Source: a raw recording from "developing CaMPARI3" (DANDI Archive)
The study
CaMPARI is a fluorescent calcium sensor that violet light converts permanently from green to red while calcium is high. It also dims reversibly on binding calcium, so active cells get darker, opposite to GCaMP. CaMPARI1 and candidate variants were expressed in mice with viral vectors and compared by two-photon imaging of visual cortex.

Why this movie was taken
It is one of many recordings made for that comparison. It shows CaMPARI1 (local AAV injection) in primary visual cortex of a living mouse, after photoconversion, excited at 950 nm. Whether stimuli were shown is not stated. The same movie is filed under 18 fields of two mice (C8 or C9), so animal and depth are uncertain. Left: fluorescence. Right: same area, fall below each pixel's 85th percentile in noise units, white for dimming. The clip lasts 39.73 s (150 frames, about 0.27 s apart, 8 raw frames averaged each), smoothed in time and space. The excerpt was placed using the authors' traces, not at random. No motion or bleaching correction; noise, tissue movement, bleaching, stray light or vessel shadows can also appear on the right. Scale not recorded.

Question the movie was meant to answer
Does CaMPARI1 fluorescence change over time in this field, and if so where and when?

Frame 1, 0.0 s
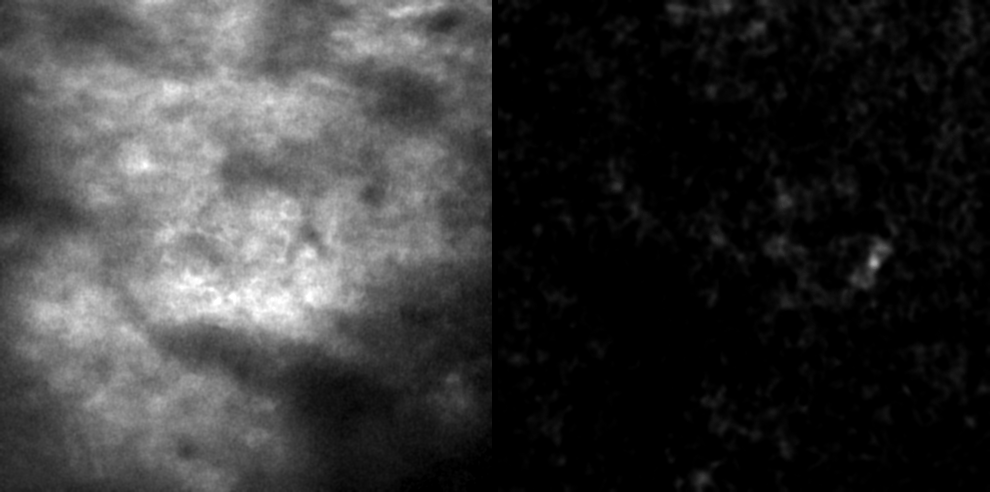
Neurons in this patch of mouse visual cortex express CaMPARI1, a calmodulin and M13 peptide fused to a photoconvertible fluorescent protein. When a neuron fires, calcium enters through voltage-gated channels, binds calmodulin and dims the sensor. As pumps and buffers clear the calcium, brightness returns. Violet light has already converted some sensor permanently, but 950 nm excitation probably reports mainly the remaining green form, so reversible dimming can still mark activity. The recording asks whether, where and when that happens.

Most of the labelled tissue is near its bright, low-calcium level for this clip. Fluorescence is diffuse and finely mottled, as expected from densely packed axons and dendrites (neuropil), with few cell bodies clearly outlined. The broad dark bands are probably shadows of overlying blood vessels, and some smaller dark gaps may be vessels or unlabelled somata.

The dimming map is nearly silent except for one compact patch beside the brightest neuropil, near the edge of a shadowed region. It could be a soma or a cluster of processes with raised calcium, but a single frame cannot exclude tissue movement or a passing change in vessel shadow. The fainter specks, including those in the close-up, are close to noise. A reversible, local time course would favour calcium.

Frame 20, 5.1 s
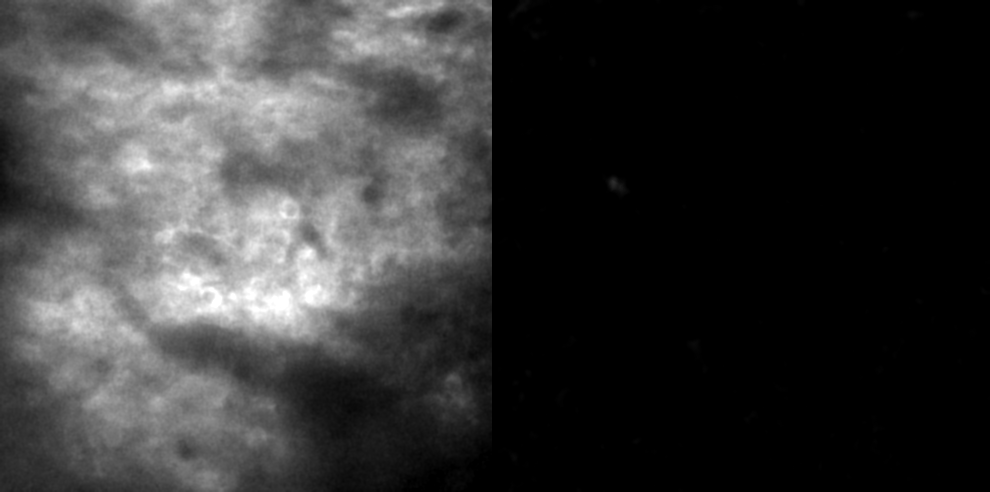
The labelled processes or cell in the compact patch return to their bright, low-calcium level. The patch stays in place and fades over about 3 s, from roughly 11% dimming at the start to barely detectable by 3.5 s, and it is gone by 5.1 s. This recovery fits calcium being pumped out and buffered, followed by its release from the sensor, which is probably slow enough to lengthen the decay. The onset preceded the clip.

The faint haze across the tissue, about 2% deep, disappears sooner, mostly between 1.1 and 2.1 s. Widespread neuropil activity subsiding could do this, but so could a small focus shift or a change in blood absorption. Because the patch outlasts the haze by more than a second, it needs its own local cause, and calcium is favoured though not proven. A weaker haze of about 1% returns briefly near 3.7 to 4.0 s.

A separate small spot, near an isolated bright structure in the neuropil, shows dimming at 3.5 s and still does at 5.1 s. It may be a locally active process. Small ring-like outlines look crisper now, possibly somata with sensor-poor nuclei, though lower noise could explain the change.

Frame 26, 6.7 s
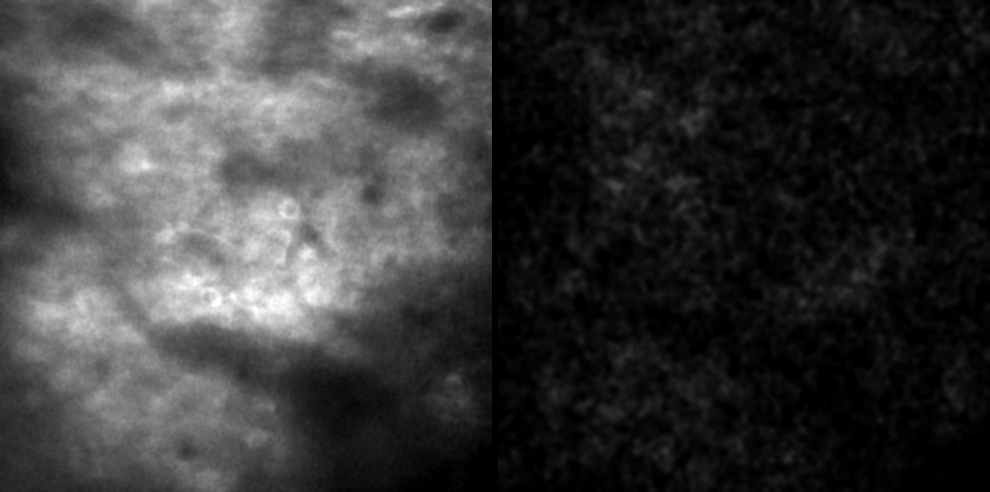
Much of the neuropil probably enters a new bout of shared activity. Dimming is almost absent until 5.6 s, emerges at about 5.9 s and spreads across the field by 6.7 s, building over roughly 0.8 s. By then tissue of every brightness, shadowed or not, has lost a similar 4 to 5% of its fluorescence; the haze merely looks clearer away from the deep shadows because more light makes a given loss easier to detect. Several slightly stronger clusters stand out. Synchronous calcium entry into many axons and dendrites would dim CaMPARI1 this way, and temporal smoothing blurs the true onset.

The ring-like structures and vessel shadows move by only a small fraction of a cell's width, too little to dim the whole field. So even a loss is also what lower laser output or increased light absorption by blood would produce. Steady bleaching does not explain a haze that faded earlier and has now returned.

The small active spot persists past 6 s, then barely stands out from the dimming around it. Its calcium may have stayed raised for about 3 s, but slight displacement of the nearby bright structure remains possible.

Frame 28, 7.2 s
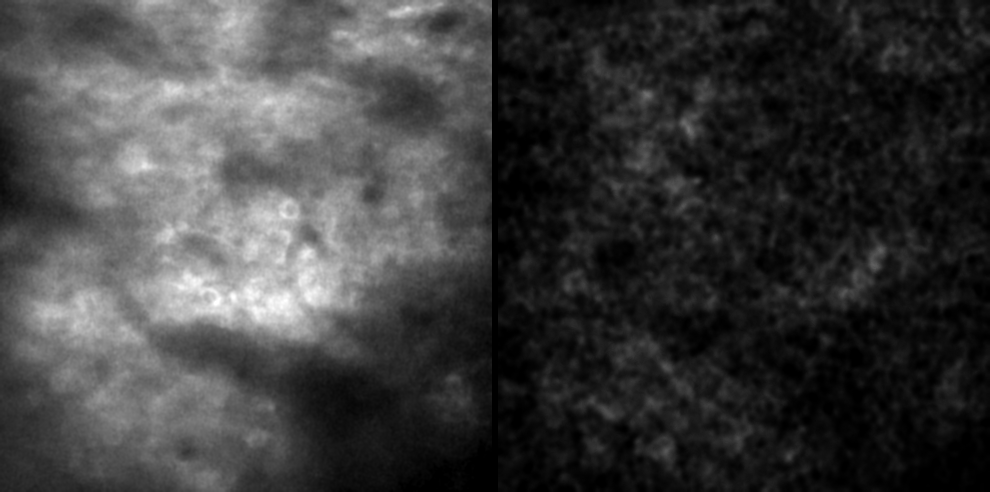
The shared dimming of the neuropil is still deepening, consistent with calcium continuing to enter axons and dendrites faster than it is cleared, or with CaMPARI1 still responding to an earlier rise. The map strengthens at 6.9 s and again at 7.2 s in largely the same places, so this looks like one growing event, now over about 1.3 s, rather than flicker.

The broad component is remarkably even: the brightest neuropil, the outlying neuropil and the shadowed tissue have each lost about 6% of their fluorescence. Dense neuropil active everywhere could do this, but so could less laser light or more light absorbed by blood, so the haze alone does not identify calcium.

On top of it, a few sites lose more, which no uniform change explains. The clearest is a cluster beside the shadowed region flanking the brightest neuropil, where the first compact patch lay, so the same cell or processes are probably active again. This cluster lies close to a vessel shadow, where a slight vessel dilation could also act, so calcium remains probable but unproven.

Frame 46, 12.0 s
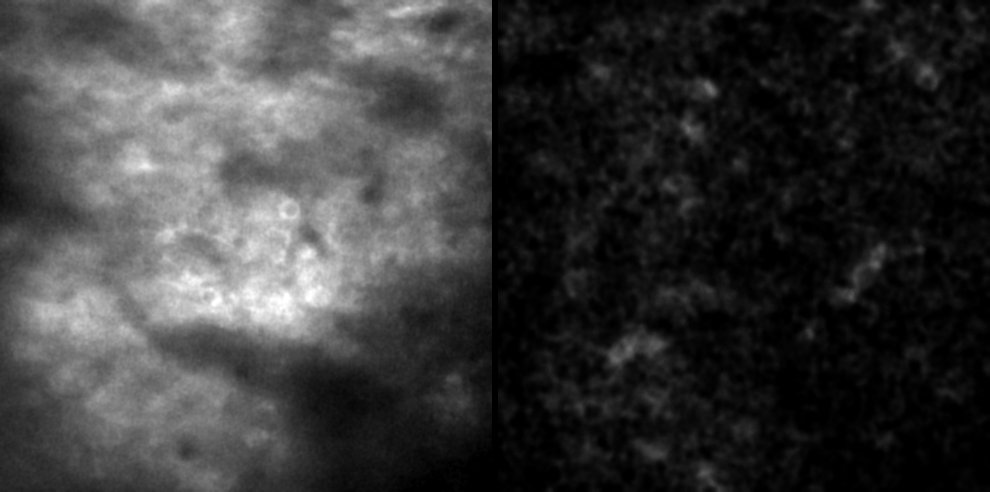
The shared neuropil response passes its peak near 8.0 s, at about 7% dimming, and subsides as calcium is probably cleared from axons and dendrites, leaving a sparse set of more strongly dimmed sites. Most of these deepen until about 9.6 to 10.7 s, to roughly 13 to 15%, then recover incompletely by 12.0 s. At least two dim as a ring about as wide as the ring-like cells, as the cytoplasm of a soma around a sensor-poor nucleus would. Their later peak fits stronger firing or slower calcium clearance in larger compartments.

The strongest site, an elongated streak at the margin of the bright neuropil, includes the patch that was recovering when the clip began, so the same cells or processes have responded twice. It could be a row of active cells or a dendrite. It runs along a shadow edge, where vessels dilating after local activity could contribute, but the deep shadow does not measurably widen. The patch beside the thin vessel-like shadow appears by 8.8 s, peaks only near 11.5 s and outlasts most others, so a vessel effect is harder to dismiss there.

Separate sites fading at different rates make a single laser-power change unlikely; the ring-shaped sites favour calcium most.

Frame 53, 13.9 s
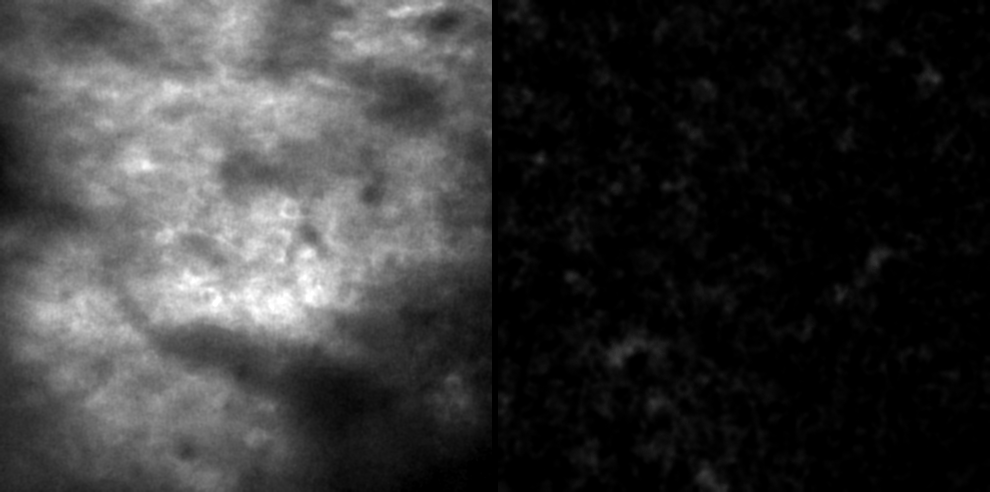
The neurons and neuropil return close to their bright, low-calcium level, ending a response that began near 5.9 s. Recovery is uneven in time: the field holds about 4.5% dimming until roughly 12.8 s, then brightens steadily, and by 13.9 s most sites are near noise. A slow tail is plausible, as calcium must be cleared and then leave CaMPARI1. The shared step after 12.8 s could instead follow the end of whatever kept the tissue active, or a fall in light absorption by blood. The ring-like cell outlines keep their contrast, so a focus change is unlikely to drive it.

The last remnants are the patch beside the thin vessel-like shadow, broken pieces of the streak and a few faint spots. Prolonged calcium could explain the patch and streak, but their shadow-edge position still allows a vessel slowly narrowing again.

One small site away from the streak emerges by 12.5 s while its surroundings fade, and weakens by 13.9 s. It may be a process active separately, though its signal is barely above noise.

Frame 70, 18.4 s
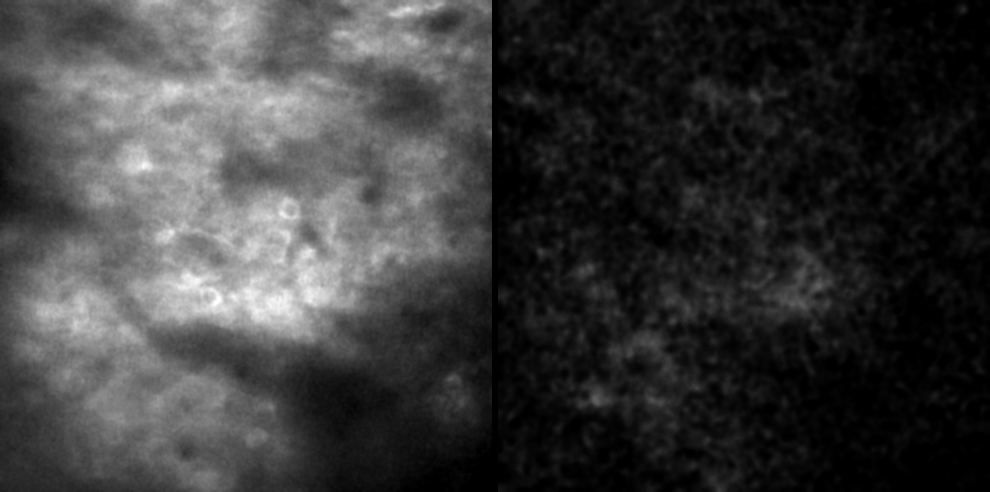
The neurons and neuropil stay near their bright, low-calcium level for about 2 s, show a weak transient dimming, then dim broadly between 17.6 and 18.4 s. First the last remnant, an arc beside the thin vessel-like shadow, fades to almost nothing by 15.5 s. Its slow loss fits lingering calcium or a vessel returning to its resting width. From about 16.3 to 17.3 s the field then dims by less than 2%, most visibly in the neuropil below the deep shadow. This could be a small local bout of activity or a brief vessel change.

The larger dimming could be another bout of shared calcium entry into axons and dendrites, but its pattern differs from the earlier one. The brightest neuropil has already lost about 6% and the darkest tissue about 4%, whereas the earlier loss was nearly even. A uniform fall in collected light would dim both by the same fraction, so this graded loss suggests stronger activity in the bright neuropil.

The tissue shifts sideways very slightly as it dims, but fine contrast hardly changes, so a focus shift is a weak explanation for the broad haze.

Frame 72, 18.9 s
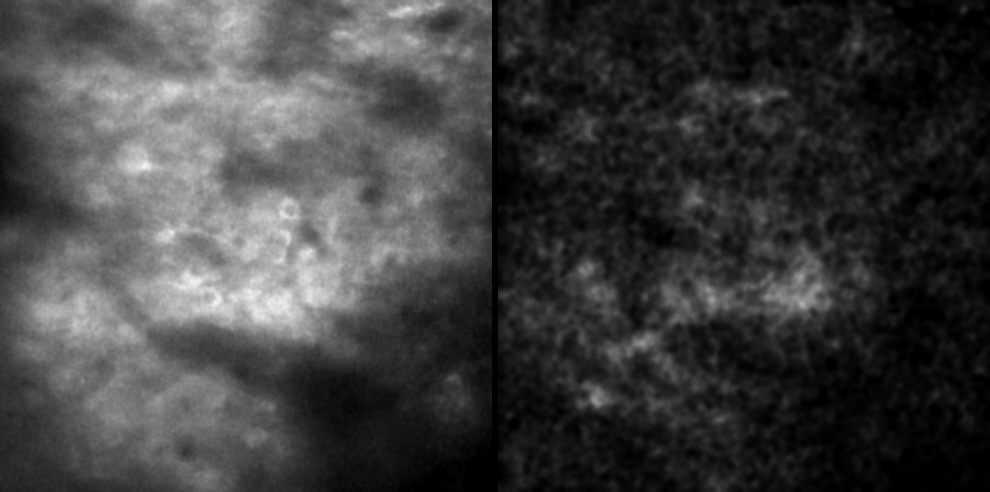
The shared dimming of the neuropil keeps deepening, as expected if calcium is still entering axons and dendrites or CaMPARI1 is still responding to a recent rise. The map strengthens at 18.7 s and again at 18.9 s in the same places, so this is one growing event, now lasting more than a second.

It is also becoming more selective. Two broad clusters in the brightest neuropil, above the shadow margin, gain most, along with a few smaller patches elsewhere. A thin curved line between the clusters holds its place and may be a dendrite, an axon or the edge of a cell. Meanwhile the bright structure beside the oval outline stays nearly silent, at under 3% when the field has lost about 7%. A uniform light loss would dim it equally, so that explanation weakens.

A small ring-like cell at the middle cluster now looks fainter, mainly along the bright crescent on one side, while the clearest ring-like cell higher up keeps its contrast. Calcium-dependent dimming of cytoplasm fits this better than focus drift. The clusters near the shadow could also include a vessel effect.

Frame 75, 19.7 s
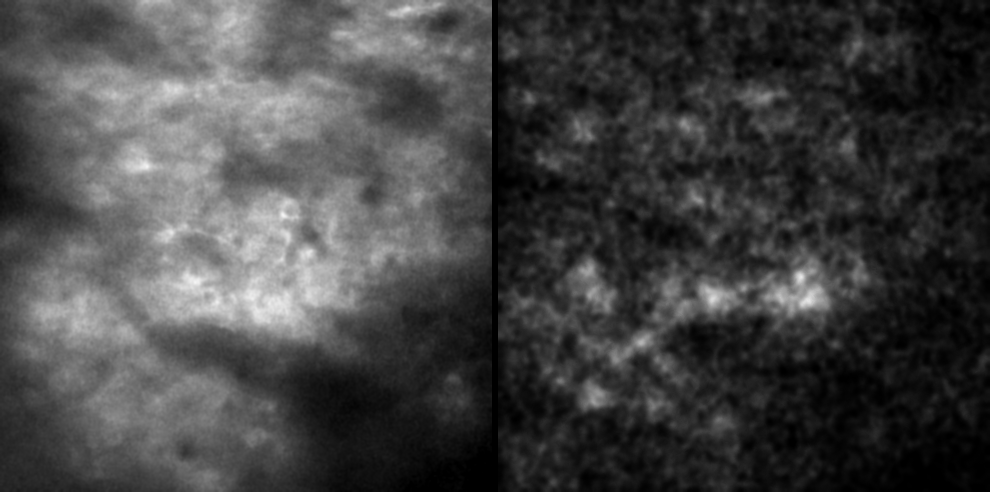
The active sites keep gaining calcium, or CaMPARI1 is still catching up with it, while the general neuropil haze deepens more slowly, from about 7 to 8%. The two clusters above the shadow margin concentrate into compact cores, mostly by 19.5 s: one in the middle cluster and at least two in the other. A patch beside the thin vessel-like shadow also strengthens. As in the first response, shared dimming gives way to fixed, more local sites, which fits somata or dense groups of processes with larger or slower calcium signals.

The middle core lies on the bright crescent at the side of a small ring-like cell, which has lost about 15% of its fluorescence, as calcium-dependent dimming of its cytoplasm or of a process against it would produce. The clearest ring-like cell higher up dims only as much as the field and keeps its contrast, so a focus shift is unlikely to be the cause.

The streak along the shadow margin now nearly joins the middle cluster. About two seconds into the response, delayed vessel widening could produce such a chain, so its neuronal origin remains unproven.

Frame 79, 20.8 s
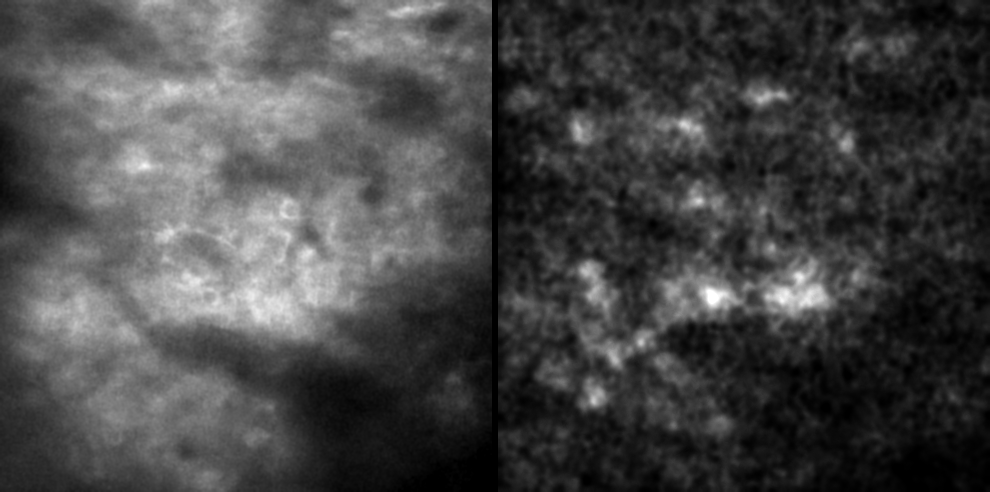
Calcium is still building in the active sites, or CaMPARI1 is still catching up with it, and they now rise well clear of a neuropil haze that is only just reaching its maximum. The haze deepens slowly to nearly 9% at 20.8 s. Over the last second the middle core deepens much faster, from about 18 to 23%, and is now the strongest site. The neighbouring cluster is close to levelling off, at up to about 20%. In neuropil well above the shadow margin, about five compact patches become distinct, mostly from 20.3 s, and hold their positions. As in the first response, local sites keep gaining after the shared dimming has slowed, and somata or dense groups of processes remain likely sources.

The patches far from the deep shadow are hard to explain by one widening vessel.

The small ring-like cell at the middle core remains discernible, but the bright crescent at its side has faded almost into the surrounding neuropil, while the clearest ring-like cell and the large oval outline stay crisp. Such selective fading fits calcium in that cell, or in a process against it, better than focus drift.

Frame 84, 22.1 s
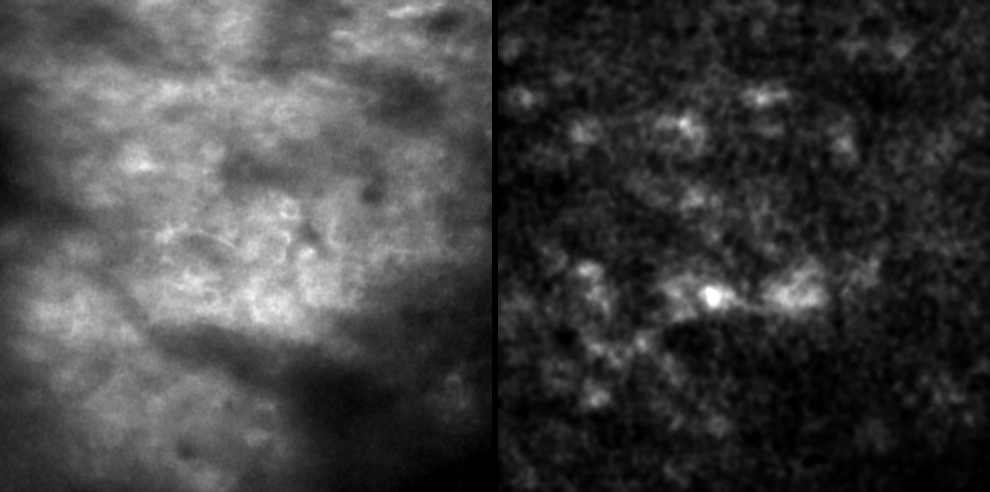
Calcium is probably being cleared from the neuropil faster than from the strongest local site, so the response is narrowing to a few sources. The general haze peaks near 21.1 s and declines steadily to 22.1 s, and the broad cluster beside the middle core loses much of its dimming. The core itself strengthens slightly to about 21.3 s and then holds at about 24%. It is compact and lies on the bright side of the small ring-like cell, so a soma that is still firing, or clearing calcium slowly, is the likeliest source.

The patches in neuropil well above the shadow margin mostly persist, while those below it fade. This staggered recovery at fixed positions is hard to produce with one change in laser power or one vessel.

Focus is a weak explanation for the core. The small ring keeps a thin outline and loses mainly its bright crescent, whereas the clearest ring-like cell dims no more than the neuropil around it and keeps its contrast. A process lying against the small cell could still be the source instead of its cytoplasm.

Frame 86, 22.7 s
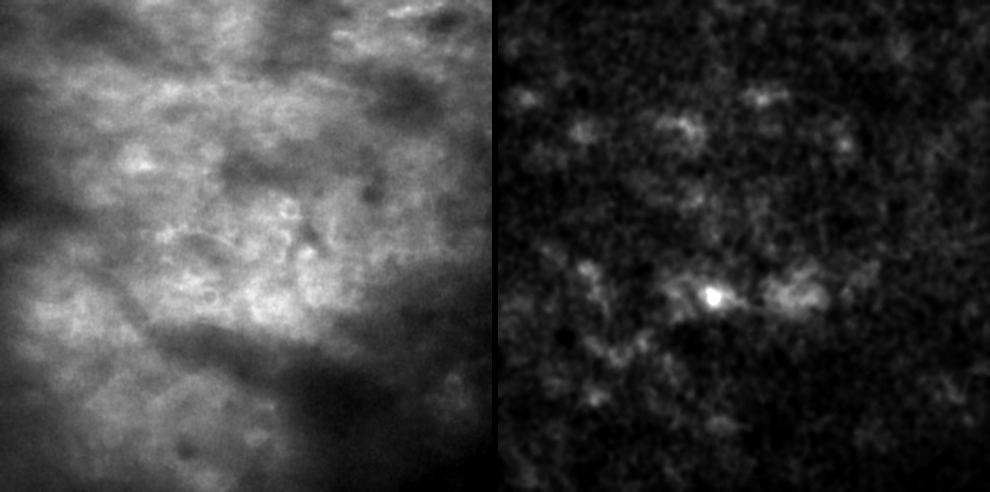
Calcium is probably still being cleared from the neuropil while the cell or processes at the middle core stay loaded, so the response keeps narrowing. Dimming falls a little in each frame to 22.7 s across the general haze, the patches well above the shadow margin and the broad cluster beside the core. The core's immediate surroundings and the thin link toward that cluster also weaken, but the core itself holds unchanged at about 24%, nearly four times the field's remaining loss. Continued firing could keep it loaded. So could slow calcium clearance or slow release from CaMPARI1, whose calcium unbinding is known to be slow (PMC6202339), though slow release alone should affect neighbouring sites too.

The small ring-like cell at the core keeps its thin outline, yet its bright side does not recover. Defocus therefore remains a weak explanation for the dimming. The overlap favours a soma, but processes crossing it cannot be excluded.

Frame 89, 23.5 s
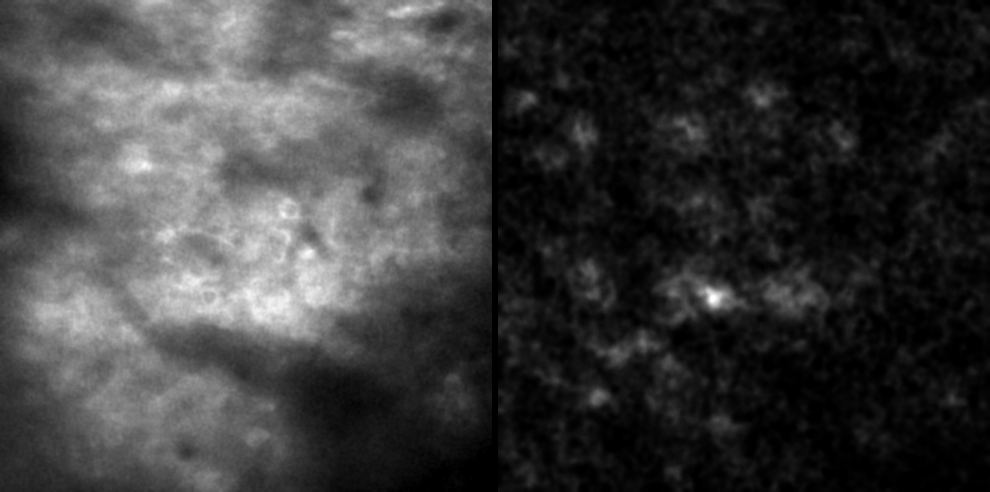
Calcium in the middle core is probably starting to fall, more than a second after the neuropil around it began its recovery. The core holds its strength to about 22.7 s, then recovers from roughly 24 to 20% by 23.5 s, without moving. Its plateau of about 1.5 s, while everything around it was recovering, is what continued firing or slow clearance in one compartment would give.

The broad cluster beside the core and most patches well above the shadow margin lose dimming gradually. One small patch toward the edge of the upper neuropil and a spot below the shadow margin change little, so recovery still varies between sites, as expected from local differences in firing or calcium clearance.

The clearest ring-like cell keeps its contrast while the core recovers, so a focus change is unlikely to contribute much. The core's reversible, fixed-position signal favours calcium in a soma or crossing processes.

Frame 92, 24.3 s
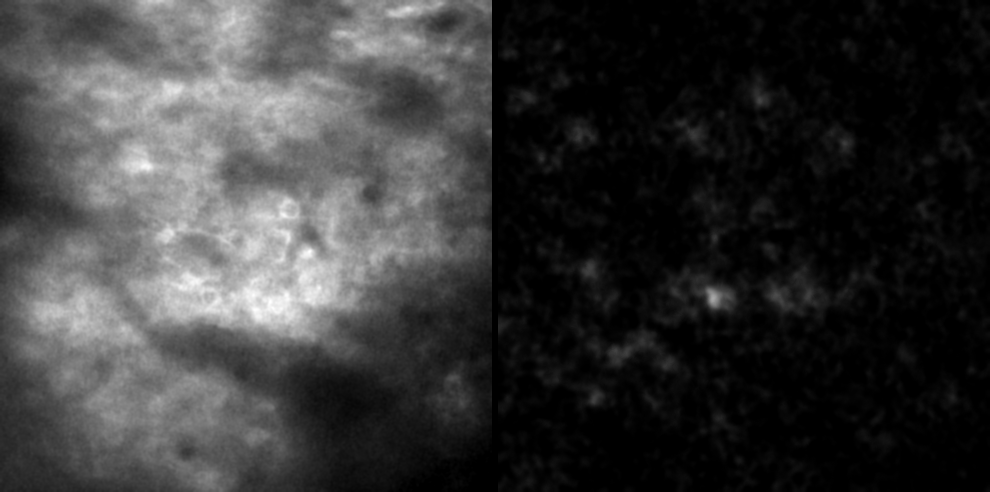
Calcium is probably being cleared across the whole field, and CaMPARI1 is regaining brightness as calcium leaves it, bringing the response that began near 17.6 s close to its end. Dimming falls at each step from 23.5 to 24.3 s. The remaining neuropil haze nearly vanishes, and the neighbouring cluster and the patches well above the shadow margin fade to faint remnants in place. The middle core now clearly recovers too: its bright centre weakens and its surrounding halo fades, leaving one compact spot, as expected if the most heavily loaded soma or processes return to baseline last.

The spot below the shadow margin and the small edge patch, which seemed to hold at 23.5 s, now fade with the rest, so their separate timing was at most a short lag. Such a shared decline could include a general rise in collected light. A focus change is less likely to drive it, because the ring-like cells stay similarly sharp throughout.

